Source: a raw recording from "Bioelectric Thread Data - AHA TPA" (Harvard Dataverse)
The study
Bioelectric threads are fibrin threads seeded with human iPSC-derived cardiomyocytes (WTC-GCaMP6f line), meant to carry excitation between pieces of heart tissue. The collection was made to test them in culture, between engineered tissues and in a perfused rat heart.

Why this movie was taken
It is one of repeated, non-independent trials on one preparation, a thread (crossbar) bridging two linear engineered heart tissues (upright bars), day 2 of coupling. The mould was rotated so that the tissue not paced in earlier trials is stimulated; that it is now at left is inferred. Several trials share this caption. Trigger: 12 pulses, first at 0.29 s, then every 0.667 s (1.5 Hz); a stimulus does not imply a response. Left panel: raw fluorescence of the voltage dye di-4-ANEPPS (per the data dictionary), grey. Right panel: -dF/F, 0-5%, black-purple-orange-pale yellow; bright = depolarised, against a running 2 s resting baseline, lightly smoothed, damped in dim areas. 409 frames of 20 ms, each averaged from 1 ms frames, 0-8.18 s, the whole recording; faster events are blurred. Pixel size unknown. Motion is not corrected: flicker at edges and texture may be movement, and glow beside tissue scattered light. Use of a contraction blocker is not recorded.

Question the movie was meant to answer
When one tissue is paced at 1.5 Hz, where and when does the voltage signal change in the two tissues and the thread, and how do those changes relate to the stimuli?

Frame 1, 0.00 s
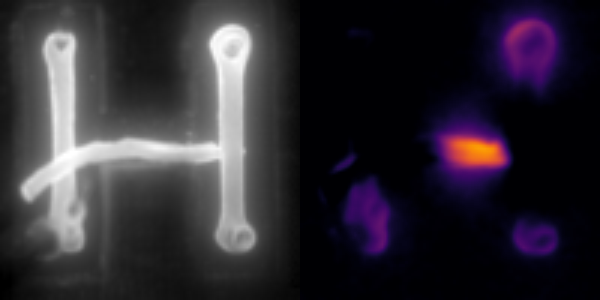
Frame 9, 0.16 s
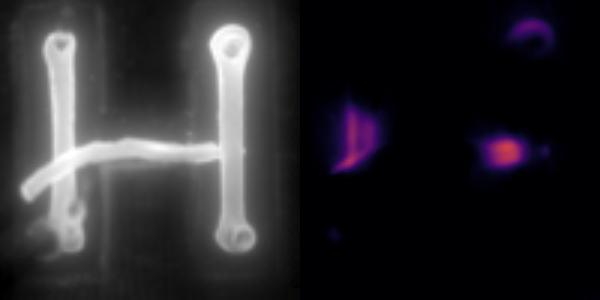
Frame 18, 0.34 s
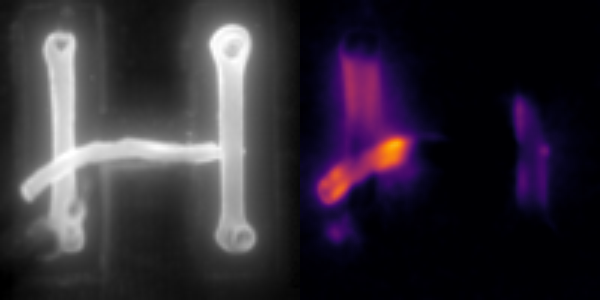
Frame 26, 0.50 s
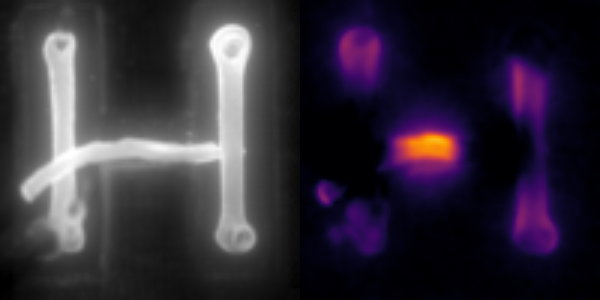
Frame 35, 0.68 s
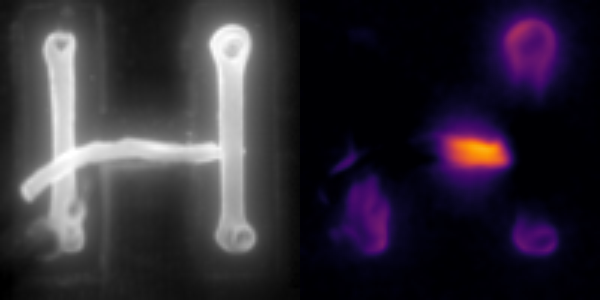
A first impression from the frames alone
The same wait is followed by different next waits, suggesting a hidden slow variable rather than simple recovery. Seen or measured in the notes: in the first run the wait stays near 0.17-0.18 s for several beats and creeps to 0.23 s before failure. In the second run it goes 0.10, 0.16, 0.20, 0.26 s, passing through the same values quickly and still conducting at 0.26 s. Established: if delay depended only on the preceding recovery time, at constant pacing each wait should predict the next, and classical Wenckebach increments usually shrink. Here the increments are about 0.06, 0.04, 0.06 s, and thread intervals in the kymograph are roughly 0.78, 0.70, 0.73 s. Inference: the junction carries memory over several beats, for example slow Na+ channel inactivation, ion loading, light exposure or altered contraction. There is thus no single critical delay. Measurement error of about one 20 ms frame limits the increment pattern, but less so the contrast between runs.

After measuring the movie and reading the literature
Same delay, different next delay after a block
In four of four recordings of one preparation, the hand-over delay from a paced heart tissue to a bridging thread grew slowly before the first missed beat, but after it a similar delay was followed by a clearly longer delay or by another miss, so the last delay alone does not set the next.

The tests that would name the cause could not be run: no 1 ms frames, no varied light, no early pause and no second preparation. What follows is about one junction in four repeated trials.

When the left tissue is paced at 1.5 Hz, its wave climbs past the crossing thread every 670 ms with a spread of 2.5 ms. The thread is entered at the crossing. The entry delay grows until a beat fails to enter (thread signal at most a tenth of normal). This is Wenckebach-type block.

In the main movie delays creep 12, 18, 22, 28, 39, 57 ms, then fail; after the miss they go -54, -3, 24, 90 ms, then fail. Delays of 22-28 ms led to 28-39 ms before the miss; 24 ms led to 90 ms after it. The shift holds in 4 of 4 trials. Using only the other trials' first runs as predictor, first-run beats miss by at most 5 ms, while the comparable beat after the drop is 59, 28 or 23 ms late, or fails. A second drop was recorded in only 2 of 4. At 0.5 Hz all four beats cross with constant delay. Averaging to 20 ms is not the source: synthetic beats return delays within about 1.4 ms, and raw fluorescence at other sites agrees.

So the last delay alone does not set the next. The rest is inference. Drift is suggested because all trials start alike, first fail at beat 7 or 8, and left-tissue conduction slows about 1 ms per second at 1.5 Hz but not at 0.5 Hz. Against drift, a step between runs fits better, and time adds nothing inside the first run. With one usable drop per trial, drift and after-pause memory cannot be separated. Thread action potentials are not longer after the pause, but the beat before each drop is about 10 ms longer in 6 of 6, so duration may contribute to failure. Simple fatigue relieved by rest explains the fast first beat, not the worse later ones. Sodium channels, ion load, light and contraction remain guesses.

The nearest paper opened describes clinical atypical Wenckebach sequences (PMC11390567). New here is only the measured change of the next-delay curve across a drop in an engineered junction. The dataset record reports successful propagation; no source paper was found.

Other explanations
1. One fixed curve of next delay on last delay: against in 4 of 4 trials; about 10%.
2. Irregular left-tissue arrival: excluded, SD 2.4-2.9 ms.
3. 20 ms averaging: synthetic beats with these delays, averaged to 20 ms with noise and a running baseline, return W with mean error within 0.5 ms and SD 1.1-1.4 ms. Glow: far tissue references and thread x=90, 130 agree.
4. Action potential duration: the first beat after the pause is not longer but slightly shorter (x=90: 225-230 ms against 229-238 ms for run 1 beats before the last; 4 of 4). Against my reading: the last conducted beat before a drop is about 10 ms longer in 6 of 6 drops (241-249 ms), so duration, or the measurement of a tail with no following beat, may contribute to failure itself. It does not account for 24->90, whose beat is 236 ms. Tissue under the crossing is not measurable cleanly.
5. Fatigue, ion load or slow Na+ inactivation relieved by rest: thread conduction and the first delay are faster after the pause, as relief predicts, but later beats are worse than run 1 at equal delay, opposite to simple relief. Load in the still-paced tissue is not excluded.
6. Two-beat memory: AICc 116.5 against 114.0 (time) and 101.4 (run). Not excluded.
7. Motion or contraction: not testable; blocker unrecorded.
8. Clock scale 20.00 or 20.05 ms: cannot bend the map; it could produce much of the stimulus-latency drift, which I do not use.

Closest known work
Nearest opened: PMC11390567 (passages), atypical Wenckebach sequences in clinical AV block: near-constant delays for several beats, then a drop and a shorter first delay. Same: slow creep, drop, reset. Differs: ECG, no next-delay map. Left as new: in one engineered tissue-thread junction, the map measured before and after a drop differs, 4 of 4 trials.
PMC3655986 (opened, passages): Nav1.5 slow inactivation recovers over hundreds of ms to seconds; a candidate clock only.
PMC5644204 (opened, passages): conduction slowing in co-cultures; no such map in the passages read.
PMC483582 (El-Sherif 1978, cited in PMC11390567): attempted, unavailable.
PMC3790875, PMC8222999: search results only, on di-4-ANEPPS effects.
Established knowledge, not retrieved: AV nodal recovery, facilitation and fatigue.

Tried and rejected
Stimulus-latency drift: dropped for clock ambiguity. Tissue at y=140 as main reference: replaced by y=100 because of thread glow. Raw pairing LT80/Th45: discounted, some beats mispaired. Time or previous delay inside run 1: no clear gain (AICc 36.6 alone; 38.3 and 36.0). Rest measured from thread repolarisation (056): most matched beats remain shifted (0.421 s -> 81 ms against 0.422 s -> 31 ms), but one run 2 beat (0.452 s -> 16 ms) does not stand off the run 1 points (0.426 s -> 21 ms). Unpaced 035 as a light-only control: rhythm too irregular. A general claim of no single critical delay: narrowed, since only two second drops exist.

